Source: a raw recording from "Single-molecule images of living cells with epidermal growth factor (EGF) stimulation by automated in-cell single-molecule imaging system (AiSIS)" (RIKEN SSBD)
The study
A microscope automatically finds, focuses and films living, serum-starved CHO-K1 (Chinese hamster ovary) cells expressing human EGF receptor fused to GFP, while a robot adds EGF or mock solution. One short movie was taken per well from the inner 60 wells of a 96-well plate; 33 wells are available.

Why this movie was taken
It is the recording of one field in well B3, part of this plate-wide collection for following receptors at single-molecule level. Grey is EGFR-GFP in the basal plasma membrane, seen by TIRF with 488 nm light; a spot can be one receptor, a cluster or unresolved neighbours. One panel, 37 µm across (0.072 µm per pixel), 100 consecutive frames 33 ms apart, 0 to 3.3 s. EGF dose or mock, and time since any addition, are unknown; no addition is recorded during the movie. Scaled to 8 bits (brightest spots may be clipped), lightly smoothed, fixed contrast, no time binning or photobleaching correction. Brightness cannot be compared between movies.

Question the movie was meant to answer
How are EGFR-GFP spots distributed on the basal membrane, and how do their position, number and brightness behave over 3.3 s?

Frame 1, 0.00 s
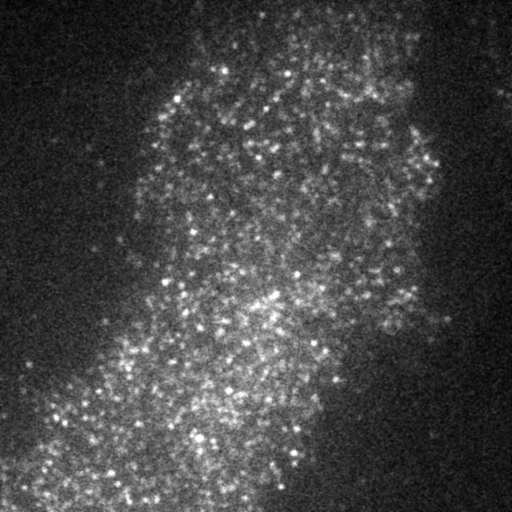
The ventral plasma membrane of one CHO-K1 cell, or possibly two touching cells, lies against the glass carrying human EGFR-GFP, a single-pass receptor tyrosine kinase. In other work, resting EGFR moves between monomers and some preformed dimers, diffusing laterally and slowing in confined zones. EGF binding favours dimers and larger clusters, in which the kinases phosphorylate each other's tails, recruit adaptors such as Grb2, and promote clathrin-mediated uptake. CHO cells have little or no EGFR of their own, so the tagged receptor probably dominates any response. Following spots for 3.3 s tests how mobile and how clustered the receptors are.

At this moment receptors populate the whole adherent footprint as hundreds of discrete spots over a diffuse haze, which is probably crowded or fast-moving receptors blurred together. The haze is denser in one half of the footprint, reflecting more receptor there or closer contact with the glass. A minority of spots are much brighter, consistent with several receptors together, perhaps in clusters or coated pits. Some spots gather along protruding margins, and others form short rows that may follow membrane folds or cortical structures. One frame shows neither mobility nor stimulation: resting and EGF-treated cells both remain possible.

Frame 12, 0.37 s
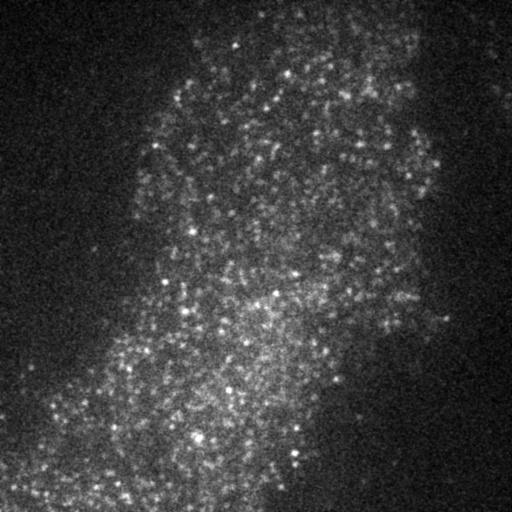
The receptors already differ in how long they stay in one place. Many of the brightest assemblies, including the large one in the haze-rich half and the pair along the lower margin, stay within roughly 0.1 µm of where they were: about three-quarters of the fifty brightest sites still hold a spot, against under a third of the fainter ones and 6% expected by chance. Persistence is graded between these extremes, so two clean mobility classes are not shown. In other work, EGFR switches between free, confined and immobile states within about a second, and the immobile ones tend to gather in clathrin-coated pits (PMC4648588). The persistent sites here are probably such clusters, pits or cortical confinement, and chance overlap of passing receptors is less likely.

Haze and spots both fade over most of the footprint, by about 17% in total, while its outline holds. This fits GFP bleaching under constant illumination better than uptake, too slow to clear receptors in 0.37 s. One bright spot near the upper left margin fades within about 0.2 s, and a faint one nearby brightens; bleaching, blinking or receptors meeting and parting could each explain these. Confined receptors occur with or without EGF (PMC10170156), so stimulation remains undecided.

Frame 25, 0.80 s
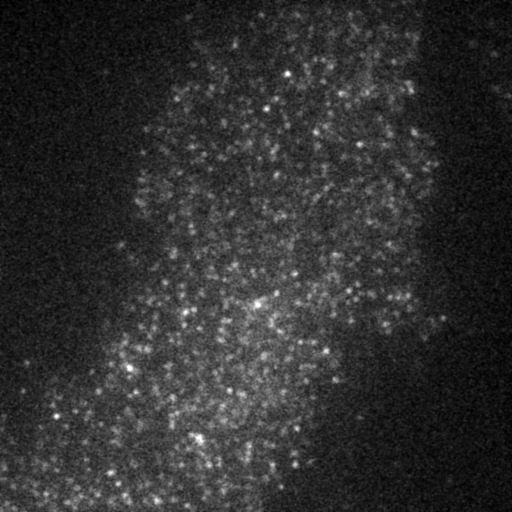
The held receptor assemblies are losing fluorescence without leaving their sites. The bright spot near the left margin of the haze-rich half loses about a third of its signal between 0.53 and 0.60 s but remains resolved in the same place. One member of the pair along the lower margin falls to about half between 0.63 and 0.80 s, while its neighbour 0.8 µm away keeps its signal. Sudden loss at one site and not the next fits GFP bleaching or blinking in assemblies with few lit receptors better than diffusion away. The large assembly nearby stays bright, probably because it holds more receptors.

One site runs against the fade: at the upper edge of the denser haze, a spot that was nearly lost at 0.43 s recovers from about 0.60 s and stays bright to 0.80 s. Mobile receptors were probably captured at a site that retains them, although GFP recovery from a dark state or membrane moving closer to the glass could do the same. This is too fast for a new clathrin coat, which elsewhere takes tens of seconds to build. The fainter receptors keep rearranging, and nothing here indicates EGF or mock.

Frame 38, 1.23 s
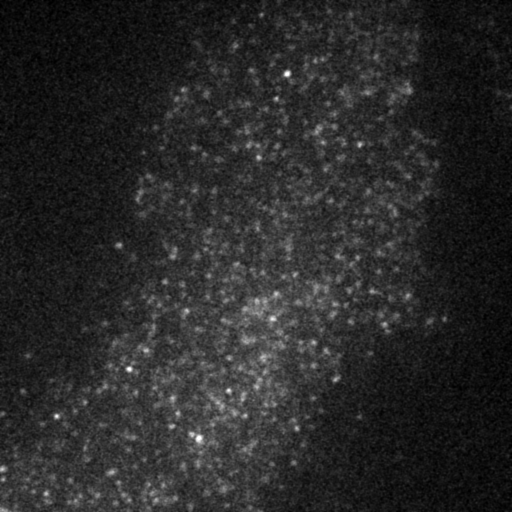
The receptors that gathered at the upper edge of the denser haze did not stay resolved as one spot: it weakens from 0.93 s and by 1.17 s has merged into a diffuse patch, while a neighbour about 1.5 µm away stands out at 1.23 s. This weakens my earlier idea of stable capture; brief trapping followed by release, or bleaching, now fits better there. A third site on the same edge has held its place since the start, so long and short stays occur side by side.

The large assembly below it remains anchored but loses its irregular, elongated form between 1.10 and 1.23 s, leaving a compact spot with a dim companion. It therefore probably contains several adjacent receptor groups, some of which bleached or dispersed. Just beside it, another site brightens at 0.87 s, stays lit for about 0.3 s and fades slowly where it sits, which is long for chance overlap and fits temporary confinement or blinking.

Isolated assemblies in the haze-poor half and near the left margin hold position through all this. Overall fading continues, still best explained by bleaching, and EGF status remains unresolved.

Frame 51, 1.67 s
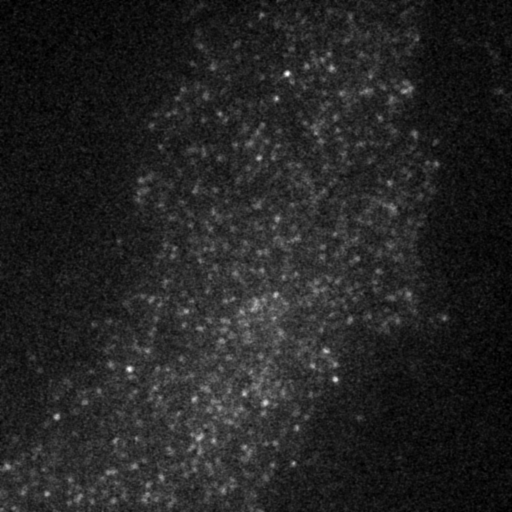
The large receptor assembly in the haze-rich half loses a substantial part of its signal abruptly and in place. It is bright through 1.37 s, drops by at least 40% at about 1.40 s, partly recovers around 1.57 s, and remains as a dim, irregular spot less than 0.1 µm from its former centre to 1.67 s. Such a step suggests that a bright group of receptors bleached or entered a dark state together or in quick succession, although escape of a bound group is possible. Budding of the whole assembly into the cell is less likely, because the remnant stays.

Retention elsewhere is unaffected. The left-margin assemblies and the isolated one in the haze-poor half hold position, and an assembly on the opposite margin keeps roughly the signal it had at the start, so it stands out more clearly as its surroundings fade. At the haze's upper edge, the neighbour seen at 1.23 s is gone by 1.30 s. The third site there, present since 0.00 s, is brightest near 1.37 s and then weakens without moving. Its brightness therefore varies at a lasting site, and this is not a short-lived visit. EGF status stays unresolved.

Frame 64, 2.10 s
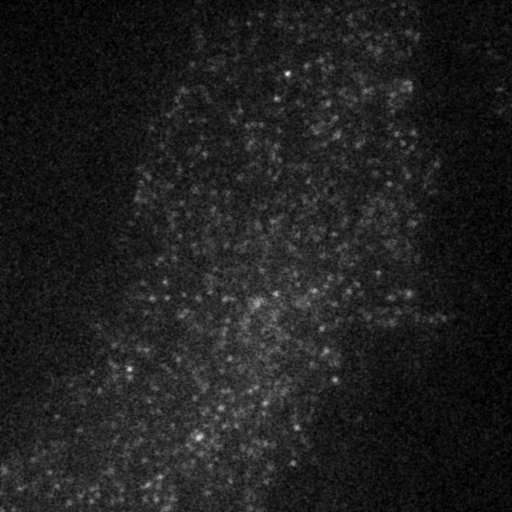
The remnant of the large assembly in the haze-rich half persists as a retained receptor site. Its signal stays on a dim plateau from 1.67 s, varying unevenly, dips near 2.03 s and rises by about a third at 2.10 s, when it looks compact. The site was never empty, so this is a brief fluctuation, through GFP returning from a dark state or a few mobile receptors arriving, and not a return of what was lost at 1.40 s.

The left-margin assembly, seen now as two sites about 0.65 µm apart, shows reversible darkening more clearly. Its brighter member falls to about 40% at 1.77 to 1.80 s and is bright again in the same place by 1.87 s, more easily explained by blinking than by departure and replacement. The assemblies in the haze-poor half and on the opposite margin also hold position, the latter dimming from about 1.93 s. Farther out along the left side, a spot steady since the start fades between 1.67 and 1.93 s. At the haze's upper edge, receptors brighten between two existing sites at 1.73 to 1.93 s and then weaken.

The total signal is down to about 40% of its start, consistent with bleaching, with no net clustering that would point to EGF.

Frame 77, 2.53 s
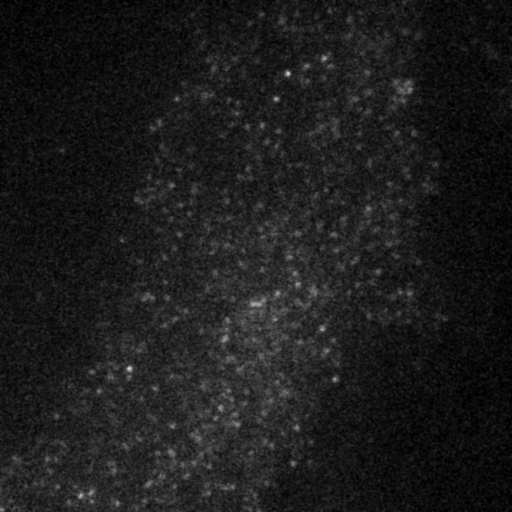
The large assembly's remnant in the haze-rich half now loses most of its remaining signal. It stays on its dim plateau, irregular in outline, until about 2.30 s and then falls steeply by 2.40 s, almost into the haze. Two separated drops, this one and the earlier one at 1.40 s, fit several adjacent receptor groups that bleached, darkened or dispersed at different moments.

The left-margin pair again supports blinking. The brighter site falls to about half at 2.13 to 2.17 s and recovers from 2.20 s; its fainter neighbour darkens from 2.20 to about 2.37 s and then returns in place. As the two vary at different times, movement of the membrane relative to the glass is an unlikely cause. On the opposite margin of this half, a stationary spot brightens from 2.07 s to a peak at 2.40 s and then dims, through either GFP recovery or transient receptor accumulation.

The pair in the haze-poor half and several spots along the lower free edge stay put while fainter receptors rearrange around them. Retention thus outlasts the fluctuations in brightness, but gives no evidence for EGF.

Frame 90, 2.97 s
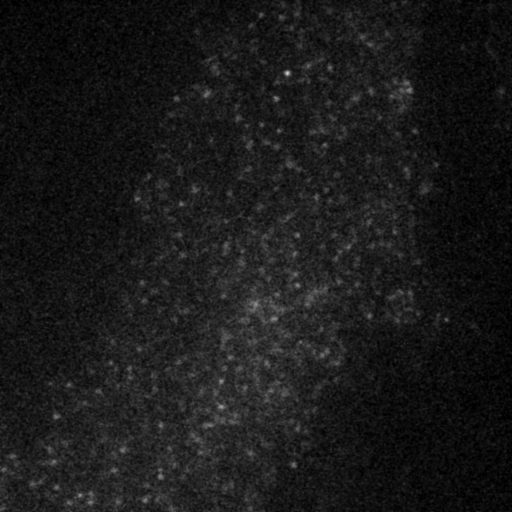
The large assembly's site lights up again in place after almost disappearing. From about 2.60 to 2.77 s a bright spot with a dim companion stands within 0.1 µm of the old centre, in nearly the arrangement last seen at 1.23 s, and by 2.83 s it has faded into the haze. Return of the same arrangement favours a lasting structure whose GFP came back from a dark state, or a trap that caught new receptors, over dispersal of the assembly.

The brighter member of the left-margin pair weakens until the two look equal at 2.67 s, and both are faint by 2.90 to 2.97 s without leaving their places. Bleaching or a dark state in a few lit receptors at each site fits best, although escape of some receptors is possible.

Along the haze's upper edge, receptors form a short row at 2.60 to 2.67 s that spreads into a diffuse patch from 2.73 s. The row lies on positions that lit up earlier, so a membrane fold or cortical barrier is more likely than chance overlap.

The brightest site in the haze-poor half holds both position and signal, and a modest one inside the haze stays put, while the opposite-margin spot fades. The overall signal keeps declining, with no sustained clustering to suggest EGF.

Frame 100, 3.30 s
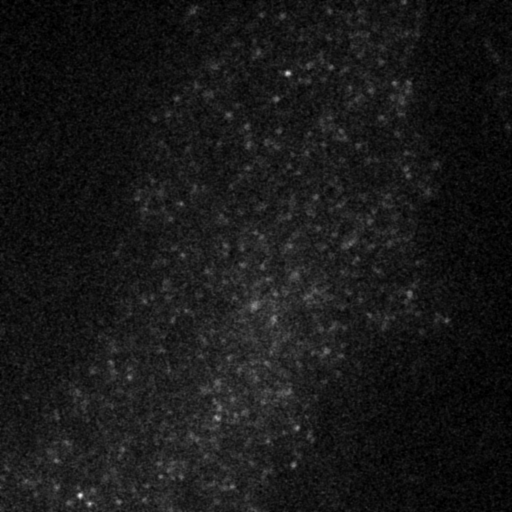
Retention persists to the end, and it reappears where it seemed to be lost. At the haze's upper edge, two receptor sites about 1.7 µm apart recur in place through most of this interval, which makes a persisting fold, pit or cortical confinement more likely there.

Deep in the haze-rich half, far from any free edge, a held site that had fluctuated in place over the preceding half second about doubles in signal from 2.97 s to its maximum at 3.30 s, beside a dimmer neighbour. GFP recovery or capture of mobile receptors could each explain this against the general fade. The left-margin pair regains a little signal at 3.20 to 3.23 s, which favours blinking over escape but only weakly at this brightness, while the brightest site in the haze-poor half stays anchored. A large static cluster should have dimmed with the surrounding GFP, so that site is probably replenished or holds a few long-surviving fluorophores.

Elsewhere the fainter receptors keep exchanging. Over 3.3 s the footprint's signal falls to about 30% of its start, by a similar fraction in nearly every region, as expected for bleaching and not for local uptake. There is no lasting net clustering, and EGF and mock remain indistinguishable here.

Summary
EGFR-GFP sits in the ventral plasma membrane, where, in other work, receptors alternate between free, confined and immobile states within about a second (PMC4648588), and EGF promotes dimers, kinase activity and clathrin-mediated uptake. At 0.00 s the receptors fill the footprint of one or two CHO-K1 cells as hundreds of spots over a haze that is denser in one half. By 0.37 s many bright assemblies have stayed put, while most faint receptors rearrange.

Lit receptors decline throughout, probably mainly through GFP bleaching. The large assembly in the haze-rich half drops abruptly at 1.40 s, stays on a dim plateau, falls again by 2.40 s, and lights up once more in place at 2.60 to 2.77 s. The left-margin assembly is two neighbouring sites that flicker separately, fitting blinking. Receptors at the haze's upper edge fade and recur, and one site deep in the haze-rich half is brightest at 3.30 s. One site in the haze-poor half stays anchored and bright. The footprint shows no lasting net clustering.

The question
The movie answers partly. Receptors are spread unevenly over the whole footprint, with extra spots at margins and denser haze in one half (0.00 s). Their persistence grades with brightness: three-quarters of the fifty brightest sites still hold a spot at 0.37 s, against under a third of the faint ones. About 15 of the hundred brightest starting sites are still occupied near 3.30 s, far more than chance. Crowding prevents reliable tracks, so diffusion rates and the size of each fraction remain unknown.

Detected spots fall from roughly 730 to 320, and the footprint's signal to about 30%, similarly in most regions. Bleaching and blinking prevent reading this as receptor loss. Some spots brighten locally. Clipping hides part of the early loss in the brightest spots, and neighbouring frames share noise, so changes shorter than about 0.07 s are not resolved. Cluster size is not measured, and neither EGF nor mock can be inferred.

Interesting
1. One receptor site in the haze-poor half keeps its position well within 0.1 µm and nearly all its signal for 3.3 s, while the footprint fades to about 30%. A large static cluster should have faded too, so receptor exchange, a few long-surviving fluorophores, or a particle that is not EGFR-GFP are the candidates. Anchoring is near certain, the cause is not. Imaging with labelled clathrin and bleaching that spot alone would separate these.

2. Receptor sites go dark and return in place. The large assembly's site is almost dark at 2.40 s and bright with its companion at 2.67 s; a site at the haze's upper edge is bright at 0.80 s, unresolved near 1.2 s and visible again from about 1.5 s. A lasting trap or membrane fold could recapture receptors, but blinking is equally plausible (good confidence in recurrence). Dye-labelled receptors that blink less, with a membrane marker, would test this.

3. At the opposite upper margin, several spots stay grouped within roughly 1.5 to 2 µm from about 0.63 to 3.13 s and are dispersed by 3.30 s, while their arrangement changes. This region keeps about half its signal, more than the footprint as a whole. A ruffle or local actin barrier could confine mobile receptors there; I am moderately sure of the group, unsure of the cause. Actin imaging and latrunculin with single-receptor tracking would test it.

